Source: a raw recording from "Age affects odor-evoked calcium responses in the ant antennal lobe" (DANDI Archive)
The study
The authors image odour responses in living clonal raider ants (Ooceraea biroi) about two weeks old (nurse-like) or two months old (forager-like), and ask whether odour coding differs with age. Ants received five general odorants and two alarm pheromones, at 3% or 48% in paraffin oil, or the solvent.

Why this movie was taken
It is one recording of that collection, not chosen for what it shows: a 61-day-old worker given 48% ethylpyrazine, a general odorant, triggered from 2.4 to 7.4 s. GCaMP6s reports calcium in Orco-positive olfactory sensory axons in the glomeruli of the right antennal lobe (up lateral, right anterior). Two-photon; 40 volumes 1.21 s apart, 0-47.18 s; 0.385 µm per pixel. Top: mean of 4 planes 25-70 µm deep; bottom: 4 planes 85-130 µm deep; glomeruli elsewhere are missed. Left: fluorescence, with separate contrast for each row. Right: dF/F against the first 3 volumes (dark grey none, brighter a rise, black -25% or lower), smoothed. Planes were aligned in x and y only: depth shifts can cause flicker or lobe-wide mottling, and bleaching slow dimming.

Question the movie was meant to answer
Does calcium in the glomeruli change around the odour pulse, and if so where, when and in which direction?

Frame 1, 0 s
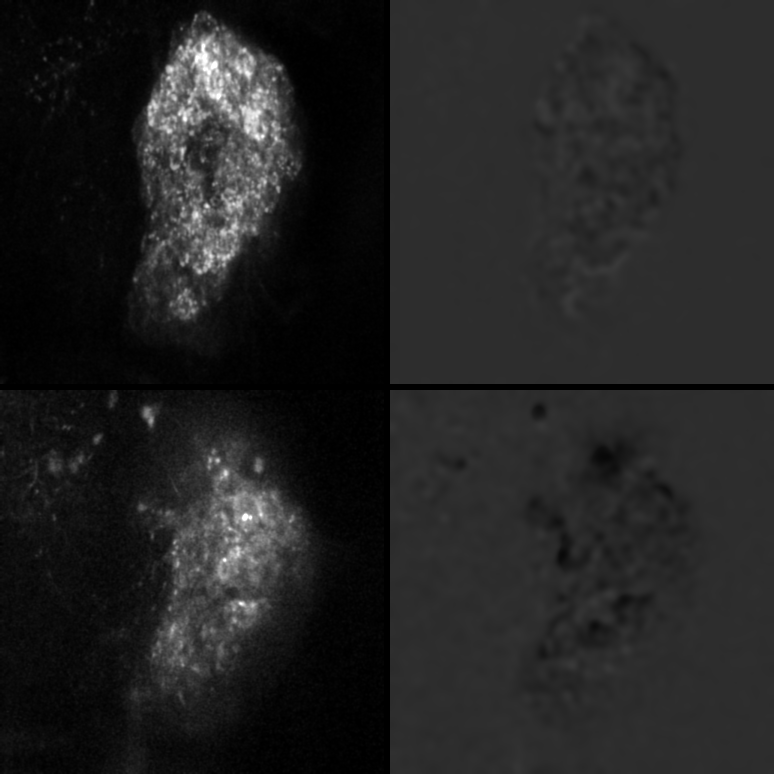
This is the right antennal lobe of an old, forager-like clonal raider ant, the first relay for smell in her brain. Olfactory sensory neurons in the antenna detect odorants through receptors that work with the co-receptor Orco, and their axons end in glomeruli. In insects generally, neurons sharing a receptor converge on the same glomerulus, so an odour's identity becomes a pattern of active glomeruli. Spikes arriving at the terminals open calcium channels, and GCaMP6s reports that calcium with a lag and a decay of seconds. Ethylpyrazine will test which of these inputs respond.

The lobe is now at rest, before the pulse. Resting GCaMP6s already outlines densely packed axon terminals in the shallower planes, around a dim core that is probably poor in Orco-positive terminals; the deeper planes are more diffuse, with scattered bright puncta. Resting brightness mixes indicator level, terminal density and baseline calcium, so bright glomeruli are not necessarily active ones.

The dF/F is nearly flat, as it must be in a volume that helps define the baseline. Small dips in the deeper planes, at the lateral end, posterior edge and medial part, mean only that signal there is below the three-volume average; slight depth movement is a likely cause, and they are not evidence of odour inhibition.

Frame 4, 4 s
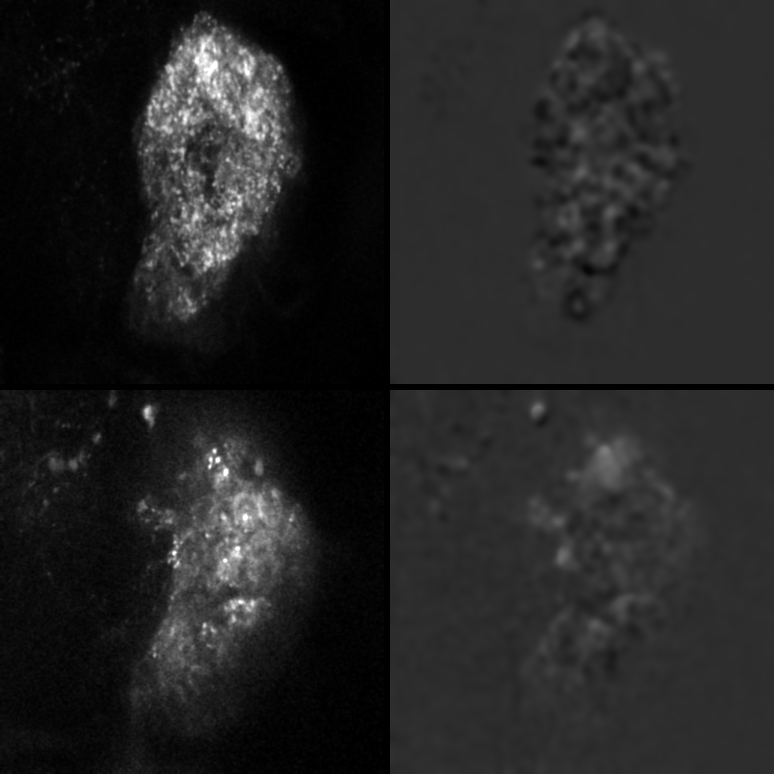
The pulse was triggered about 1.2 s ago, but no glomerulus yet shows a calcium rise that can be credited to ethylpyrazine. In the deeper planes, GCaMP6s signal is now about 25-30% above baseline at the lateral end and along the posterior edge, and 10-20% above it in patches of the medial part. These are largely the places that were below baseline at 0 s, and they had already brightened by about 2.4 s, too early for odour-driven calcium. A small structure outside the lobe follows the same course, so the tissue has probably shifted in depth, mainly between 1.2 and 2.4 s, and brought different axon terminals into these planes. The lateral patch also brightens at this time in the same ant's ethanol trial, as movement would predict.

In the shallower planes dF/F is a fine mosaic of small rises and dips, with a dark ring at the medial glomerulus, rather than whole glomeruli brightening. Odour travel, receptor transduction and the indicator's slow rise could still be delaying a response. The lateral patch could hide a weak one; only further growth beyond this shift would show it.

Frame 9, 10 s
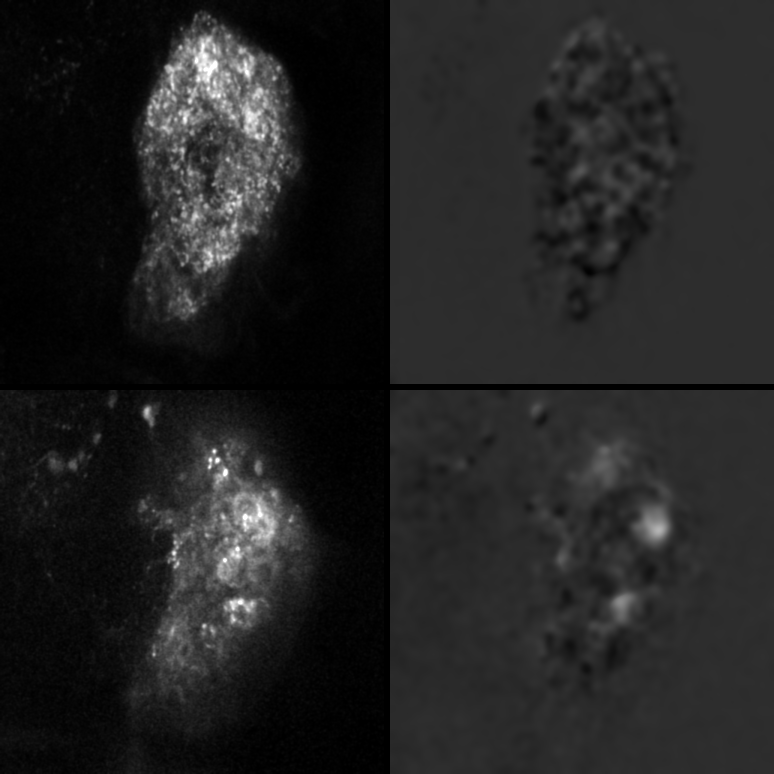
Ethylpyrazine has now probably activated a sparse set of inputs: calcium is rising in two compact spots in the deeper planes, while most of the imaged lobe shows no comparable rise. The anterolateral one, about glomerulus-sized, emerges near 7 s, reaches about 50% above baseline now, and its terminals are visibly brighter in the fluorescence too. The more medial one had stood about 15% above baseline since the early tissue shift, steps up in the same volume near 7 s, and reaches about 35%. Both keep growing while the lateral and posterior patches hold or fade, so drift alone explains them poorly, and the lateral patch looks less like a hidden response.

The rises begin almost 5 s after the trigger and continue past its end. A second ethylpyrazine trial in this ant shows a rise in the matching anterolateral position beginning one volume earlier, near 6 s, whereas her ethanol trial shows none there. Slow odour delivery and GCaMP6s kinetics probably both contribute to the delay, and the shared step gives no evidence that the two inputs differ in sensitivity.

The shallower planes keep their fine mosaic, without a whole-glomerulus rise. Dips beside the active spots and in the medial part could be depth shift, so they do not establish inhibition.

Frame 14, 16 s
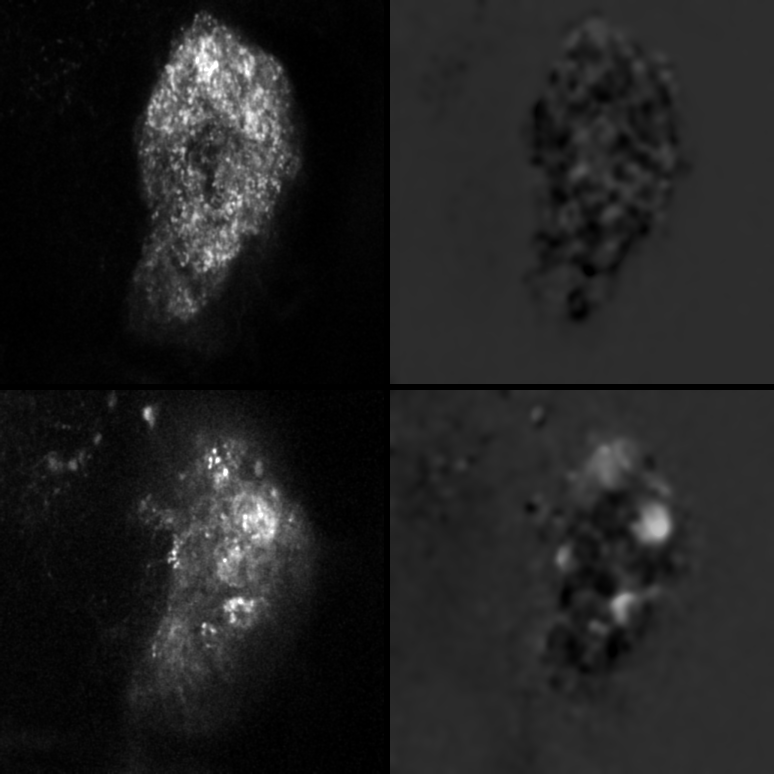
The two candidate ethylpyrazine inputs stay elevated instead of recovering. The anterolateral glomerulus climbs steeply to nearly 60% by about 11-12 s and then more slowly to nearly 70% now, more than 8 s after the trigger ended, with its terminals bright in the fluorescence. GCaMP6s decay alone would probably have brought it down by now, so its axons are probably still being driven, perhaps by lingering vapour or slowly adapting receptors. In Drosophila, concentrated odour can keep olfactory sensory neurons active after a pulse, for reasons left open (PMC4994068). A depth shift could support part of the signal, but the matching position rises and stays high in this ant's second ethylpyrazine trial too.

The medial spot is less secure: it persists at about 43% but looks more angular, as a partly displaced structure might. Dips deepen gradually between and medial to the spots, with slight darkening in the shallower planes too, while the lateral patch flickers without steady growth and a small posterior-edge spot sharpens. GABAergic presynaptic inhibition, known in other insects, could lower terminal calcium, but such mottled, lobe-wide dips fit depth movement plus bleaching at least as well. The compact anterolateral rise remains the best odour response.

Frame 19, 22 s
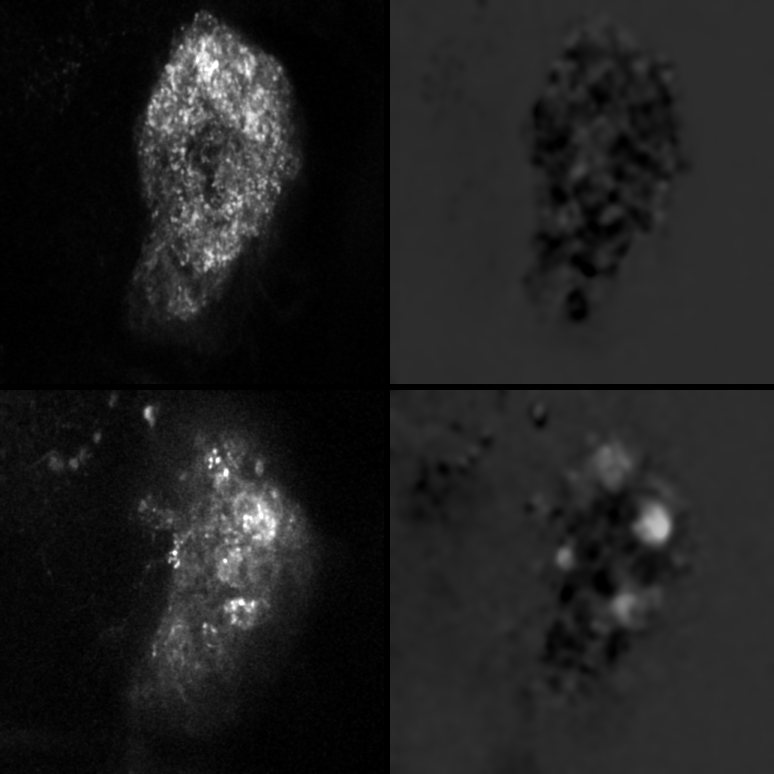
The anterolateral input is still strongly elevated almost 15 s after the trigger ended: it peaked near 75% above baseline at about 18-19 s and is near 70% now. The medial one peaked near 50% at about 17-18 s, then falls from about 19 s to near 33% and loses its angular edge. That fall sets in as the tissue moves, so it need not mean that its axons have stopped firing sooner.

The brief movement helps separate calcium from drift. At 18-19 s the bright structure outside the lobe shows a paired dark and bright edge, as a displaced object would. The lateral patch, fading since about 17 s, and the posterior-edge spot are both at their dimmest then, and both return by 21-22 s, so those two are probably largely movement. The anterolateral glomerulus barely changes, which strengthens its case as a real, sustained response, although a steady depth offset could still contribute.

Dips in the deeper medial part and the mosaic darkening of the shallower planes persist, still without a clear case for inhibition.

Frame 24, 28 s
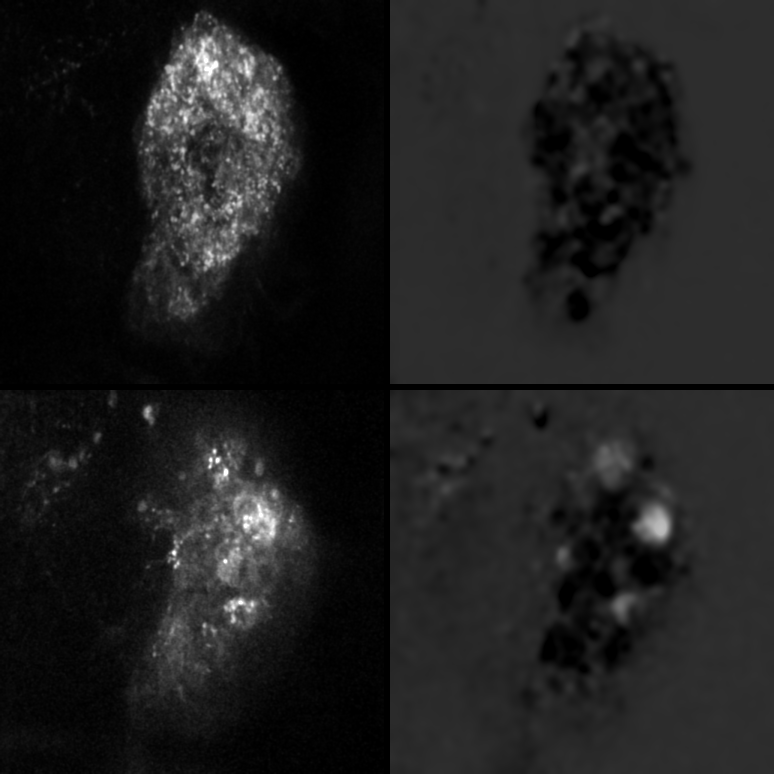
The anterolateral input remains strongly elevated about 20 s after the trigger ended, with at most a slight decline, while the medial one shrinks to a small, irregular remnant. An indicator tail alone is unlikely to explain such a plateau. Continued drive of the anterolateral axons or a lasting depth offset remain possible, and this recording cannot fully separate them.

The tissue has moved again. At about 24-25 s, puncta posterolateral to the lobe switch from below baseline to slightly above it, and new ones appear in the fluorescence, as expected if different structures entered the imaged depth. Over the same seconds, dips deepen in the medial part and around the medial spot, and the shallower mosaic darkens. Their late timing and spread across both depth ranges favour movement plus bleaching over odour-evoked inhibition. The posterior-edge spot fades gradually and the lateral patch holds. Because its surroundings are changing, the medial spot's decline cannot be read simply as recovery of calcium.

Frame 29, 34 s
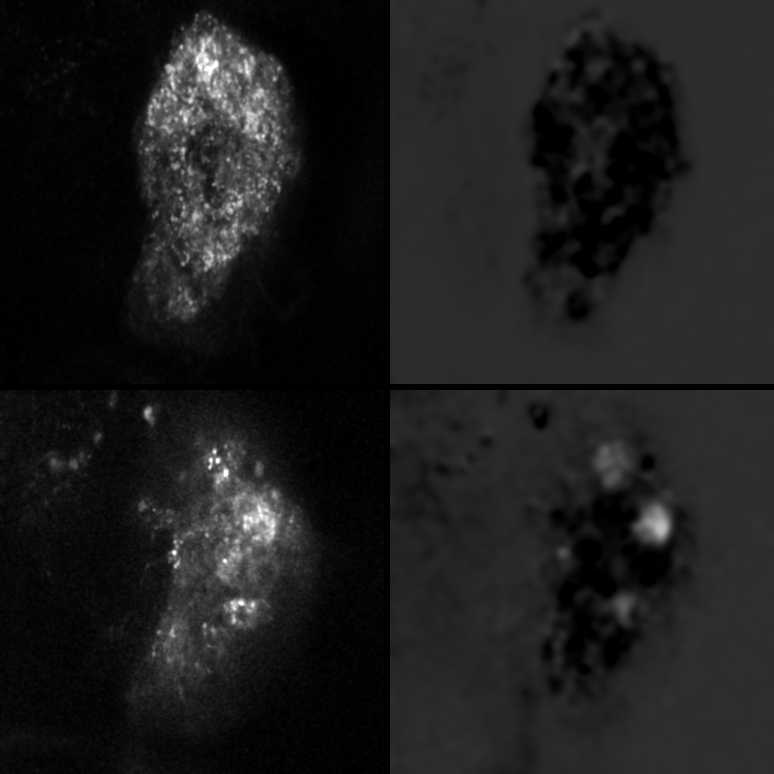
The anterolateral input remains clearly elevated almost 27 s after the trigger ended, falling slowly from about 63 to 54% above baseline, while the medial remnant keeps dimming. The rest of the deeper lobe is dimming too, and measured against it the anterolateral glomerulus has hardly changed, so bleaching could account for most of its decline. No new glomerulus joins them, so the candidate ethylpyrazine response stays confined to these few inputs. A plateau this long suggests prolonged axonal drive, from slowly adapting receptors or persistent vapour. Ordinary slow delivery does not readily explain it, because a shallower glomerulus that rose to ethanol in this same ant fell back near baseline within about 11 s of the pulse ending.

The tissue is still moving: from about 29 s the puncta posterolateral to the lobe fall back toward and below baseline, and a broad dip in the deeper medial part breaks into smaller patches. In the shallower planes the mosaic darkens further, with the dark spot in the medial glomerulus persisting. Bleaching could explain the slow general dimming but not these local changes, which fit shifting depth. The dips therefore still give no clear evidence of odour-evoked inhibition. The lateral patch holds and the posterior-edge spot fades to a faint remnant.

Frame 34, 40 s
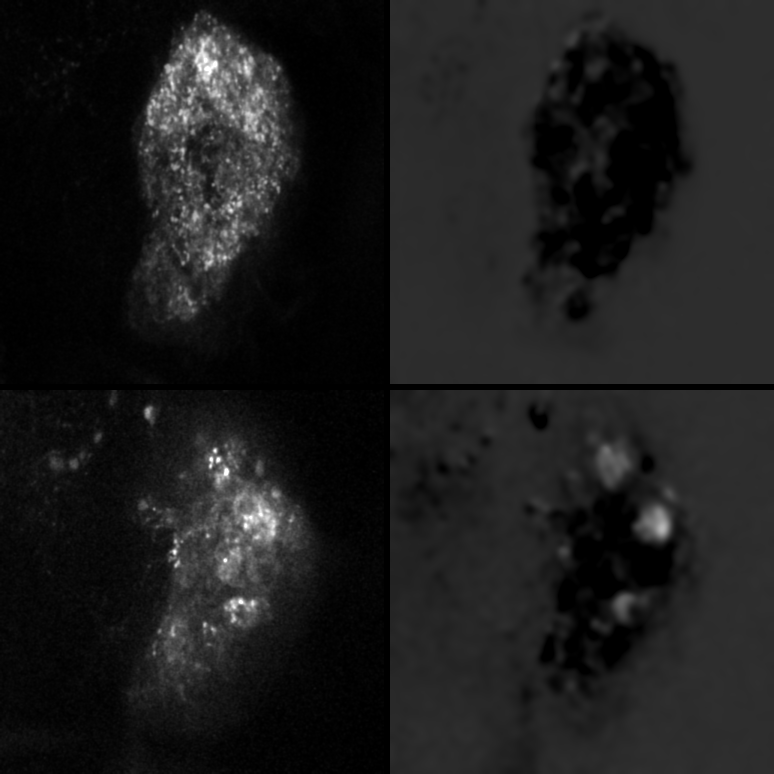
The anterolateral input stays clearly elevated about 33 s after the trigger ended, though its rise has slipped from about 54 to 43% above baseline as the lobe around it also dims. Measured against the rest of the deeper lobe it has hardly fallen, so bleaching could account for most of this. The medial spot, by contrast, proves sensitive to tissue movement. With no second pulse, it brightens abruptly at 35-36 s, from about 14 to 35%, takes a crescent shape and falls back near 15% by 39-40 s. A small spot on its posteromedial side brightens and fades with it. At 36-38 s the bright structure outside the lobe again shows paired dark and bright edges, and the posterior-edge spot brightens and fades too. Fresh calcium entry in one set of axons would not explain these changes together; shifted terminals would.

The medial spot's time course is therefore too contaminated by movement to read as recovery or re-activation, and even its status as an ethylpyrazine response is less secure. A bright spot in the matching region also flickers up in this ant's ethanol trial, and it shows no sustained rise in her second ethylpyrazine trial, although the imaged depth differs there. The anterolateral glomerulus shows no matching rise or fall, so it remains the best candidate. The shallower planes darken further overall, consistent with bleaching plus drift.

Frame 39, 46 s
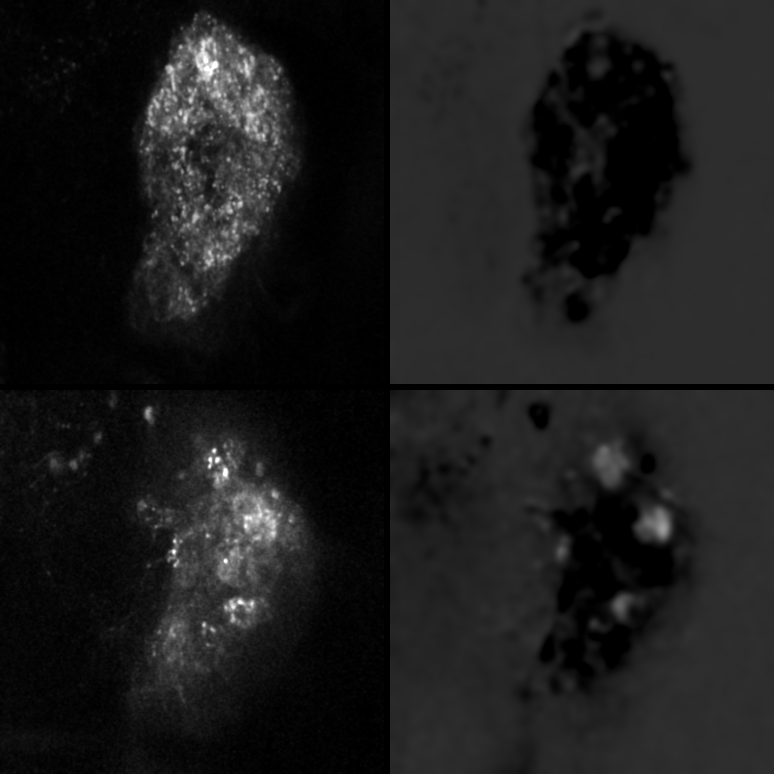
The anterolateral input keeps declining slowly but has still not recovered almost 39 s after the trigger ended. Its dF/F has fallen from about 43% at 40 s to 34%, less than half its peak, and becomes less even, while the glomerulus remains the strongest rise in the lobe. Dimming of the surrounding terminals suggests that bleaching takes a large share of that fall, with perhaps a small true decline in the last seconds. GCaMP6s decay alone cannot explain so long a response. Prolonged axonal drive probably sustains it, since the matching position also stays high to the end of this ant's second ethylpyrazine trial; a depth offset may still change its size.

The medial spot stays as a small crescent near 10%, neither recovering nor growing, and the lateral patch holds. At 46 s the posterior-edge spot brightens slightly, within its earlier movement-linked fluctuations. The widespread dips persist in both depth ranges with no recovery, as expected from bleaching plus displaced terminals, so they still do not establish inhibition.

Ethylpyrazine therefore most likely raised calcium in one anterolateral glomerulus of the deeper planes, beginning near 7 s, and less certainly in a medial spot that stepped up at the same time. Because the response outlasts the recording, its full duration remains unknown.

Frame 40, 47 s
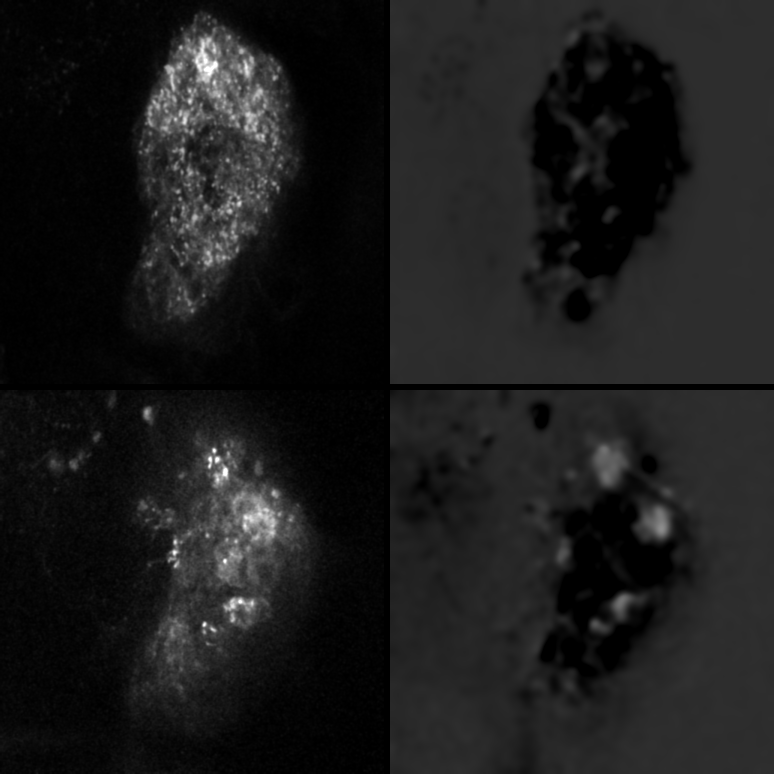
No new odour response appears in this last 1.2 s. The anterolateral input dims slightly, to about 30% above baseline, but remains elevated about 40 s after the trigger ended, so the recording stops before its recovery can be measured.

The clearest change lies at and beside the medial crescent, which strengthens slightly while the small neighbouring spot on its posteromedial side returns from below baseline and terminal puncta there stand out more in the fluorescence. Axons activated by ethylpyrazine would hardly begin responding this late, and the same pair brightened together during the movement at 35-38 s. A fine dark line sharpens along the lobe's anterolateral border in the same volume, so a small tissue shift probably moved different terminals into focus. Spontaneous firing is possible, but one volume cannot show it.

The returning spot again shows how readily movement can produce a local rise in this medial region, leaving the medial response uncertain. The lateral patch and widespread dips persist, so the anterolateral glomerulus remains the only well-supported response.

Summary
Olfactory sensory axons carry odour signals from the ant's antenna into antennal-lobe glomeruli, where arriving spikes admit calcium that GCaMP6s reports. In this forager-like worker, the inputs were near baseline at 0 s. By 4 s the only changes were patches in the deeper planes that had appeared with a tissue shift by 2.4 s, too early to be odour-driven.

After the 2.4-7.4 s ethylpyrazine trigger, calcium rose in one compact anterolateral glomerulus of the deeper planes. The rise emerged near 7 s, passed 55% above baseline by 11 s and peaked near 75% at about 18-19 s. It then fell slowly to about 30% at 47 s without recovering. Most of that fall matches the dimming of surrounding terminals, so it may be largely bleaching. A more medial spot, already slightly raised by the early shift, stepped up in the same volume near 7 s, weakened from about 19 s, then rebounded at 35-36 s with tissue movement, so its calcium origin is uncertain.

The shallower planes showed no whole-glomerulus rise. They darkened progressively as a mosaic, as did much of the deeper medial part, which fits bleaching plus depth drift. Further tissue shifts came at about 18-19, 24-25, 29-31 and 35-38 s.

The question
Largely answered. Calcium most likely increased in one anterolateral glomerulus of the deeper planes, starting near 7 s, late in the pulse. The 10 s frame shows it best against 0 s, and the 28, 40 and 47 s frames show it persisting. It did not follow the movements that altered its neighbours. In a second ethylpyrazine trial of this ant the matching position rose from about 6 s, more strongly, and stayed high to the end; in her ethanol trial it did not rise.

The medial rise, also clear at 10 s, is less certain because its later course followed movement and it did not return as a sustained rise in the second trial. The lateral patch probably reflects depth shift, since it appeared too early and also flickered in the ethanol trial. Decreases are widespread at 28-47 s but give no clear evidence of inhibition. Without a solvent trial checked for this ant, and with recordings that end before recovery, full specificity and duration remain open.

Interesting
1. The anterolateral input stays elevated about 40 s after the trigger ended, and this persistence repeats in the second trial, so a chance depth offset is an unlikely cause. A shallower glomerulus that rose to ethanol in the same ant fell back near baseline within about 11 s of the pulse ending. The ethylpyrazine axons may adapt slowly, or this odorant may linger on the antenna or in the air. I am fairly confident that calcium stays high, but not why. A vapour sensor at the antenna, longer recordings and a calcium-insensitive reference fluorophore would separate these.

2. Even at 48%, few glomeruli rise. The shallower planes can report a whole-glomerulus response, since one appeared there to ethanol, so their silence here is informative. Ethylpyrazine may activate few, narrowly tuned receptors, although weak responses could be masked by dimming and unimaged glomeruli missed. My confidence is moderate for these planes and low for the whole lobe. Whole-lobe imaging across a concentration series, with solvent trials, would test it.

3. Fluorescent puncta and fibre-like structures lie posterolateral to the lobe and shift in and out of the imaged depth. They could be GCaMP6s-bearing processes of other neurons, or autofluorescent tissue. I am sure they are there, but not what they are. Imaging ants without the transgene, and staining for GCaMP6s and Orco together, would identify them.

